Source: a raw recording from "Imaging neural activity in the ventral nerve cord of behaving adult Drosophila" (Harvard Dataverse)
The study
The authors open the dorsal thorax of adult flies to reach the nerve cord, and image neurons by two-photon microscopy while the tethered fly moves its legs on an air-supported ball.

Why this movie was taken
It is one whole trial of many collected to learn what Moonwalker Ascending Neurons (MAN), which run from nerve cord to brain, do during natural behaviour. The female expresses GCaMP6s (cyan, calcium) and tdTomato (red, activity-independent) in MAN; overlap is white. Left: x-z cross-section of the neck connective, depth vertical. A dorsal and a ventral pair are labelled, but spots are not individually identified, may include other axons, and are elongated by the optics; the fly's left/right is unrecorded. Cyan rising relative to red reports calcium; shared changes or shifts suggest tissue motion, which is uncorrected. Right: infrared side view, one snapshot per frame; computed yellow tint marks pixels that moved. Steps and walking direction are not resolved. 300 frames, 0.821 s apart, 0-245.4 s; each neural frame is the smoothed mean of 2 scans. 0.104 µm/px horizontally; depth and camera scales unknown. No air puff detected; no control group.

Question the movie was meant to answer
Does calcium in these axons change over the trial, and is any change related to the fly's movements?

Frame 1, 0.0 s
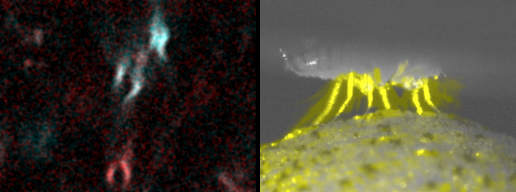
Moonwalker Ascending Neurons (MAN) carry signals from the ventral nerve cord, which houses the leg motor circuits, through the neck connective to the brain. Here their axons are caught in cross-section on that route. When an axon fires, voltage-gated channels normally admit calcium, which GCaMP6s binds and reports by brightening, over a few tenths of a second to seconds. tdTomato in the same neurons ignores calcium, so it gives a reference for expression and tissue movement. The trial asks whether the GCaMP6s signal rises relative to tdTomato when the fly moves. Activity locked to movement could inform the brain about what the body is doing, though timing alone would not show what drives it.

The fly is active at the start: its visible legs and the ball surface beneath them are tagged as moving, so the legs are probably turning the ball, in a direction this snapshot cannot give. Several labelled profiles lie in the connective. The brightest, near the top, is rich in GCaMP6s; two slender profiles below it carry both proteins, and a deeper ring is almost purely tdTomato. These differences could reflect calcium, expression or depth, and the profiles cannot be assigned to particular MAN axons. One frame provides no resting baseline, so whether calcium is already raised remains open.

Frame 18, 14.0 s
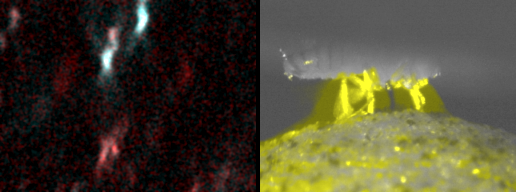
The fly keeps moving, yet its labelled axons give no convincing sign of a calcium change. The legs change posture and stay tagged as moving with the ball throughout; by 14.0 s they are gathered closer under the body, and the tip of the abdomen, still at first, is now moving too.

The connective is being pushed about, probably by the fly's own muscle contractions and body movements. Its profiles shift, split and merge from moment to moment, with tdTomato displaced as well as GCaMP6s. The two slender profiles I described, and the deep ring, may each be one profile recorded twice as tissue moved between the two averaged scans. When such copies overlap, both labels look brighter and more compact, which could explain the bright middle profile now. The upper profiles remain GCaMP6s-rich and the deep one almost purely tdTomato. With no rest period yet, steady activity during movement cannot be excluded.

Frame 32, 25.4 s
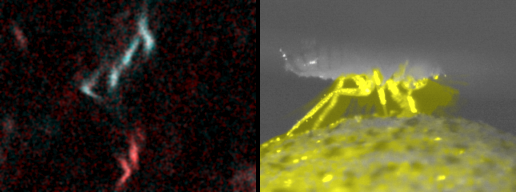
The fly keeps its legs working on the ball without a pause, now in a more spread stance with the hind legs repeatedly reaching back past the abdomen and the front legs sweeping ahead. The abdomen tip, moving at 14.0 s, goes still by about 18 s, and GCaMP6s shows no clear change relative to tdTomato when it does.

The connective is still being jolted, probably by the forces of leg movement. The upper axon profiles separate, rejoin and separate again, and the deep tdTomato profile doubles at some of the same moments. That agreement strengthens the idea that single axons are recorded twice as tissue moves between averaged scans. The slanted streaks now seen are probably profiles dragged sideways while the scan passed through depth. Their GCaMP6s looks dimmer, but it is also smeared, so this is not evidence of falling calcium. Continuous movement still leaves no resting baseline.

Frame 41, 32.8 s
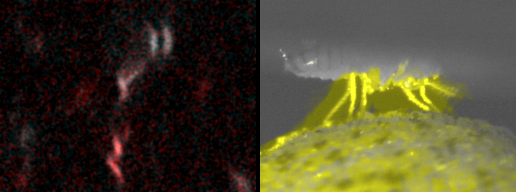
Calcium has probably fallen in the upper and middle axons while the fly keeps working its legs. Through 27.9 s these profiles are rich in GCaMP6s; by 29.5 s GCaMP6s has dropped relative to tdTomato, most clearly in the middle one, and it stays low through 32.8 s even as the profiles double and rejoin. Doubling or blur should dilute both labels alike, so it does not easily explain the changed balance. A slide that brought a different stretch of tissue into the plane could still contribute.

The pace fits less firing followed by calcium clearance and GCaMP6s unbinding, which take up to a few seconds. Some of the earlier GCaMP6s richness was therefore probably raised calcium, not just expression. The legs and ball are tagged as moving throughout, so leg movement alone does not keep the signal high. The hind legs, stretched far back until 26.3 s, are drawn in by 27.9 s, but one such coincidence cannot link the signal to a particular action.

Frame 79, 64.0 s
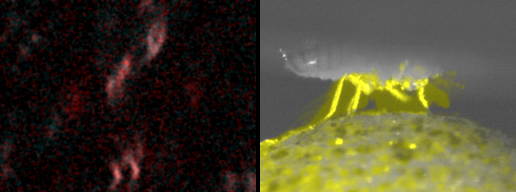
Calcium recovers quickly in the upper and middle axons, then swings twice more while the fly keeps moving. GCaMP6s is back in excess in the upper axon by 33.7 s, sinks below tdTomato again at 41.1-41.9 s, is restored by 43.5 s and stays strong at 48.4 and 53.3 s. It then drains away over several seconds: by 59.1 s the middle profile has lost its GCaMP6s excess while the upper keeps a little, and by 63-64 s both are mostly tdTomato. Repeated swings make the earlier fall more credible as a calcium change, probably bouts of firing lasting from a few to many seconds, although tissue shifting through the plane could still contribute.

The deep profile has an event of its own. Its GCaMP6s jumps within one frame, by 37.8 s, to nearly match tdTomato, holds through 42.7 s and fades by about 48 s. It is thus not almost purely tdTomato, as I had said. This fast rise and slow decay look like calcium, and it stays high just while the other two dip, which argues against a uniform signal change.

Legs and ball are tagged as moving in both states. The hind legs reach far back at 37.8 and 53.3 s and are closer in at 64.0 s, so calcium may track how the fly moves, but these snapshots cannot establish that.

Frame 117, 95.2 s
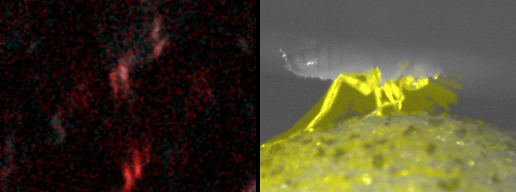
Calcium makes another large swing in the upper and middle axons, again without the fly stopping. GCaMP6s climbs from 64.8 s, is well above tdTomato in the upper axon by 66.5 s and is still high at 74.7 s, but by 79.6 s both are mostly tdTomato and from about 81 to 92 s almost purely so, the lowest calcium yet. The fall takes a few seconds, which fits firing that stops and calcium that clears. GCaMP6s stirs slightly in both at 92.7-93.6 s but sinks back by 95.2 s. The deep profile remains tdTomato-rich throughout, even when it and the upper profile double together at 68.9 s, so doubling alone does not create the GCaMP6s rise. The two upper axons probably share an input that the deep one lacks, although tissue shifts remain possible.

The hind-leg match I suggested now fails: a hind leg reaches far back at 84.5 s while calcium is low, and legs are less extended during the rise at 68.9 s. The ball's surface streaks at 90.3 s, probably from fast turning, yet GCaMP6s stays low, so vigorous movement alone does not raise calcium either.

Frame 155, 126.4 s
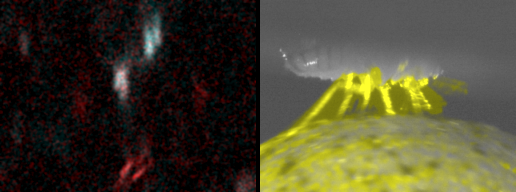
Calcium makes the steepest and largest rise so far in the upper and middle axons. First comes a small, incomplete one: GCaMP6s nears tdTomato in both at 97.7 s, then fades by 104-106 s. GCaMP6s then climbs from almost nothing at 105.9 s to a clear excess in both by 107.5 s, and stays high, with brief partial dips, at 110.8, 115.7 and 121.5 s. A rise within two frames that holds for some 18 s suggests sustained firing, since one brief burst would normally fade within a few seconds. By 126.4 s GCaMP6s is starting down in both. The middle axon reaches an even balance first, but it also began from a lower GCaMP6s level, so this need not mean that it stopped firing earlier. The two probably share a drive.

The deep profile stays tdTomato-rich throughout. The middle profile doubles in both states, tdTomato-rich at 100.1 s and GCaMP6s-rich at 121.5 s, so tissue jolts do not set the balance.

The legs never stop, and the ball streaks with calcium low (105.9 s) and high (121.5 s). At 106.7 s, as the steep rise begins, the ball looks sharp and less of it is tagged, probably a momentary slowing. Firing may follow such a transition, another feature of the movement that these snapshots miss, or an internal state.

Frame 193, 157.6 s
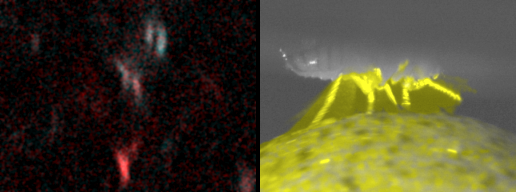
Calcium falls and recovers twice in the upper and middle axons. Both are mostly tdTomato at 131.3 s, so the previous bout had ended, yet GCaMP6s is in excess again by 133.8 s, probably because firing resumed. The excess persists at 137.1 and 142.0 s and through about 150 s. By 152.7 s the middle axon leans toward tdTomato, and at 153.5 s both do. GCaMP6s rebounds at 155.1 s, then slips back by 157.6 s, mostly in the middle one. The two fall together at 152 s once the middle axon's lower starting level is allowed for, which supports a shared drive and gives no sign that the middle one stops first. The deep profile stays tdTomato-dominated, with a modest GCaMP6s gain at 135-140 s.

The connective is bent and displaced sideways at 142.0 and 146.9 s, probably by a body movement, so the ratios there are less secure; the rise preceded this displacement.

The legs keep moving, but the ball's sharper texture suggests slower turning at 131.3 s, with calcium low but about to rise, and at 142.0 and 146.9 s, with it already high. Ball speed in these snapshots therefore does not by itself set calcium.

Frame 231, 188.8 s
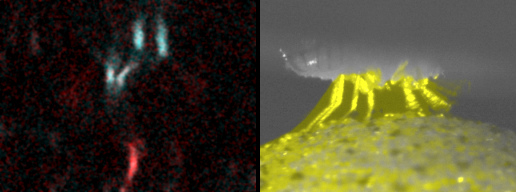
Calcium swings twice more in the upper and middle axons. GCaMP6s climbs in both by 162.5 s, before the previous bout had fully cleared, and is strong at 168.3 s and still high at 173.2 s. By 178.1 s it is draining from both in step; the middle axon merely reaches a tdTomato lean sooner because its GCaMP6s starts lower. At 183.8 s both are almost purely tdTomato, yet by 185.5 s GCaMP6s is back in excess and at 188.8 s still high, so firing probably stopped long enough for calcium to clear, then restarted within two frames.

At 168.3 and 183.8 s the two axons are single, compact and similarly placed but have opposite label balance. That is strong evidence for calcium over tissue motion, although a shift along the connective would go unseen. The deep profile stays tdTomato-dominated throughout.

The legs keep moving. A hind leg reaches far back at both 162.5 s, with calcium high, and 183.8 s, with it low, so neither that posture nor leg movement itself predicts firing.

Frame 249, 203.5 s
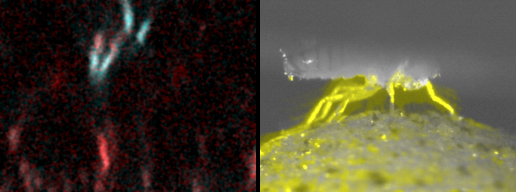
Calcium stays raised in the upper and middle axons for most of this interval, with a partial dip, so firing probably waxes and wanes without stopping long enough to clear. GCaMP6s is strong in both at 193.7 s, sinks from 198.6 s to just below tdTomato at 199.4-200.3 s, most clearly in the middle one, and is in excess again by 201.9 s. At the bottom of the dip the profiles are single and compact, so it is probably a real, brief fall. The deep profile stays tdTomato-dominated throughout.

At 203.5 s both copies of the middle profile have a tdTomato-rich upper end above a GCaMP6s-rich part. The middle profile may therefore contain two neighbouring axons, so its mixed balance need not report one cell's calcium. Profiles have also shifted upward, and deeper labelled ones appear.

From about 200 s less of the legs is tagged as moving, as if stepping gave way to a different action. By 203.5 s the fly gathers its rear legs and moves its abdomen tip, while part of one leg is untagged and the ball looks sharp, probably turning slowly. Calcium recovers as this change begins, so high calcium does not require fast turning.

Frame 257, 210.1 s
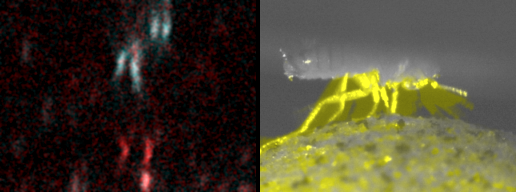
The fly nearly stops turning the ball, yet calcium stays raised in its upper and middle axons. The ball streaks at 206.8 s, but at 207.6 and 208.5 s its surface is sharp and almost untagged. At 208.5 s the front legs stand planted and untagged while the hind legs still sweep behind the body and the abdomen tip moves, probably grooming of the rear. By 209.3 s the ball is partly moving again, and at 210.1 s a front leg is lifted clear of it.

GCaMP6s exceeds tdTomato in both axons when they are single and compact (204.4, 207.6 and 208.5 s), so the sustained activity under way since 185 s, broken only by the brief dip near 200 s, outlasts the halt. Turning the ball is therefore not needed to keep the signal up, at least for a second or two, although GCaMP6s is too slow to reveal brief pauses in firing. The middle profile nears an even balance at 209.3 s but regains a slight excess at 210.1 s, within the variation between jolted frames. The deep profile stays tdTomato-dominated.

The tdTomato-rich upper end of the middle profile persists while that profile is single at 204.4 s and recurs later, though it is not evident at 207.6 s. This supports a second, less active axon alongside it, but does not prove one.

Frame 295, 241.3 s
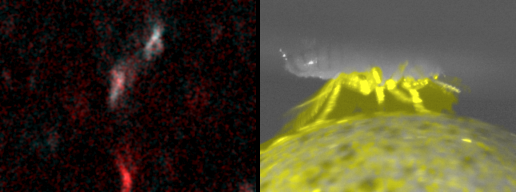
The long calcium plateau breaks up into shorter swings in the upper and middle axons. GCaMP6s is strong in both at 215.0 s and still in excess at 220.8 s. By 225.7 s the middle axon leans toward tdTomato while the upper keeps more GCaMP6s; at 226.5-227.3 s it is low in both. Both are GCaMP6s-rich again at 228.2-230.6 s and mostly tdTomato by 236.4 s. They then rise to a new peak at 238.8 s, and by 241.3 s are already falling, the middle one ahead. In these three falls the middle axon leads by about one frame, so it may stop firing or clear calcium slightly sooner. Firing probably now stops and restarts every several seconds. The deep profile stays tdTomato-dominated.

At 230.6 s a tdTomato-rich spot sits just above the GCaMP6s-rich middle profile, further supporting a less active neighbouring axon.

The legs work throughout, and a front leg reaches forward at both 210.1 s, with calcium high, and 236.4 s, with it low. At 227.3 s, as one rise begins, fewer leg and ball pixels are tagged, a hint of momentary slowing. These axons' calcium therefore changes repeatedly during ongoing movement, but without a long rest or resolved steps the trial cannot show which action, if any, it follows.

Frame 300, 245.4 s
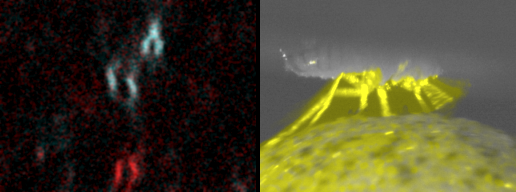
Calcium surges once more in the upper and middle axons as the trial ends. Their GCaMP6s goes on falling after 241.3 s, leaving both leaning toward tdTomato through 243.8 s, then rises well into excess within two frames, by 245.4 s. At 244.6 s one copy of the upper axon, and less clearly of the middle one, is already richer in GCaMP6s than the other; if the copies are successive scans, they probably catch firing starting in both axons nearly together. That supports a shared drive, electrical coupling or a common input. The deep profile stays tdTomato-dominated while doubling at 245.4 s, so motion alone does not explain the rise.

The legs keep moving. The ball looks sharper at 243.8 and 244.6 s and less of the legs is tagged at 244.6 s, probably slower movement as the rise begins, then the ball streaks at 245.4 s. Similar slowing came at the rise of 106.7 s and just before that of 133 s, so a brief slowing or change of gait may accompany the onsets. Slowing also occurs without a rise, as at 79.6 s, when calcium goes on falling. Across the trial, calcium in these axons swings repeatedly during ongoing movement; its link to any particular action remains unresolved.

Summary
Moonwalker Ascending Neurons carry signals from the leg-controlling nerve cord to the brain. Firing admits calcium, which brightens GCaMP6s over tdTomato. In this trial the upper and middle axon profiles, probably the dorsal pair, swing repeatedly and largely together. Calcium is probably high from the start to about 27 s, dips at 31 and 41-42 s, is strong at 48.4-53.3 s and low at 63-64 s. It rises from 65 s, is lowest at about 81-92 s, recovers only partly at 97.7 s, and jumps between 105.9 and 107.5 s to a plateau of some 18 s. After dips at 131-132 and 153-154 s and a deep low at 183.8 s it stays mostly raised from 185 to 224 s. It then fluctuates faster, with lows at 227, 236 and 243 s, and surges at 245.4 s. Rises take one to three seconds and falls several; bouts lasting many seconds suggest sustained or repeated firing. A deep profile, possibly ventral, stays mostly tdTomato apart from one event at 37.8-45 s. The legs work almost throughout; the ball nearly stops once, at 207.6-208.5 s, when only the hind legs keep sweeping. The connective is repeatedly jolted, so axons often appear doubled.

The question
The movie answers it partly. Calcium very probably changes in the upper and middle axons: at 168.3 and 183.8 s they are single and similarly placed yet have opposite GCaMP6s/tdTomato balance, while the deep profile does not follow. Tissue sliding along the connective is less likely but cannot be fully excluded. No simple link to movement is shown. The legs work while calcium is low (31, 105.9 s) and high (121.5, 203.5 s), the ball streaks in both states (105.9, 121.5 s), and calcium stays high while the ball is nearly still (207.6-208.5 s). Rises do tend to begin when less of the legs is tagged as moving (32.8-33.7, 41.9, 106.7, 227.3, 244.6 s), more often than chance shifts in time would give. That link is weak, was found after the fact and has exceptions (79.6 s), so it is only a hint that onset goes with a brief change in stepping. In a wider study of ascending neurons these cells were most active during pushing of the ball and backward walking (PMC10076225); neither can be recognised here.

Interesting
1. The two upper axons swing through slow bouts during nearly continuous movement. They may report an internal state or an unresolved action, such as pushing or backward walking. The bouts are likely; their meaning is a guess. Ball rotation and joint angles recorded with motion-corrected ratios could test it, above all at the rises.

2. The middle axon falls about one to one and a half seconds before the upper one in some bouts (58, 225, 232, 240 s), but in step with it in others (78, 128, 152, 178 s), and rises look nearly simultaneous (244.6-245.4 s). The two probably share a drive; a difference in firing duration or calcium clearance, or a tdTomato-rich neighbour (203.5, 230.6 s), may shape the middle signal. The shared swings are secure, the lead less so. Sparse labelling of single axons and electrical recordings could separate these.

3. The deep profile barely follows the others, yet its GCaMP6s jumps at 37.8 s and fades over about 10 s, just as they dip. It therefore probably contains working GCaMP6s and receives different input, or is not a MAN axon. The difference is fairly secure, the reason unknown. Tracing it and stimulating it directly would help.

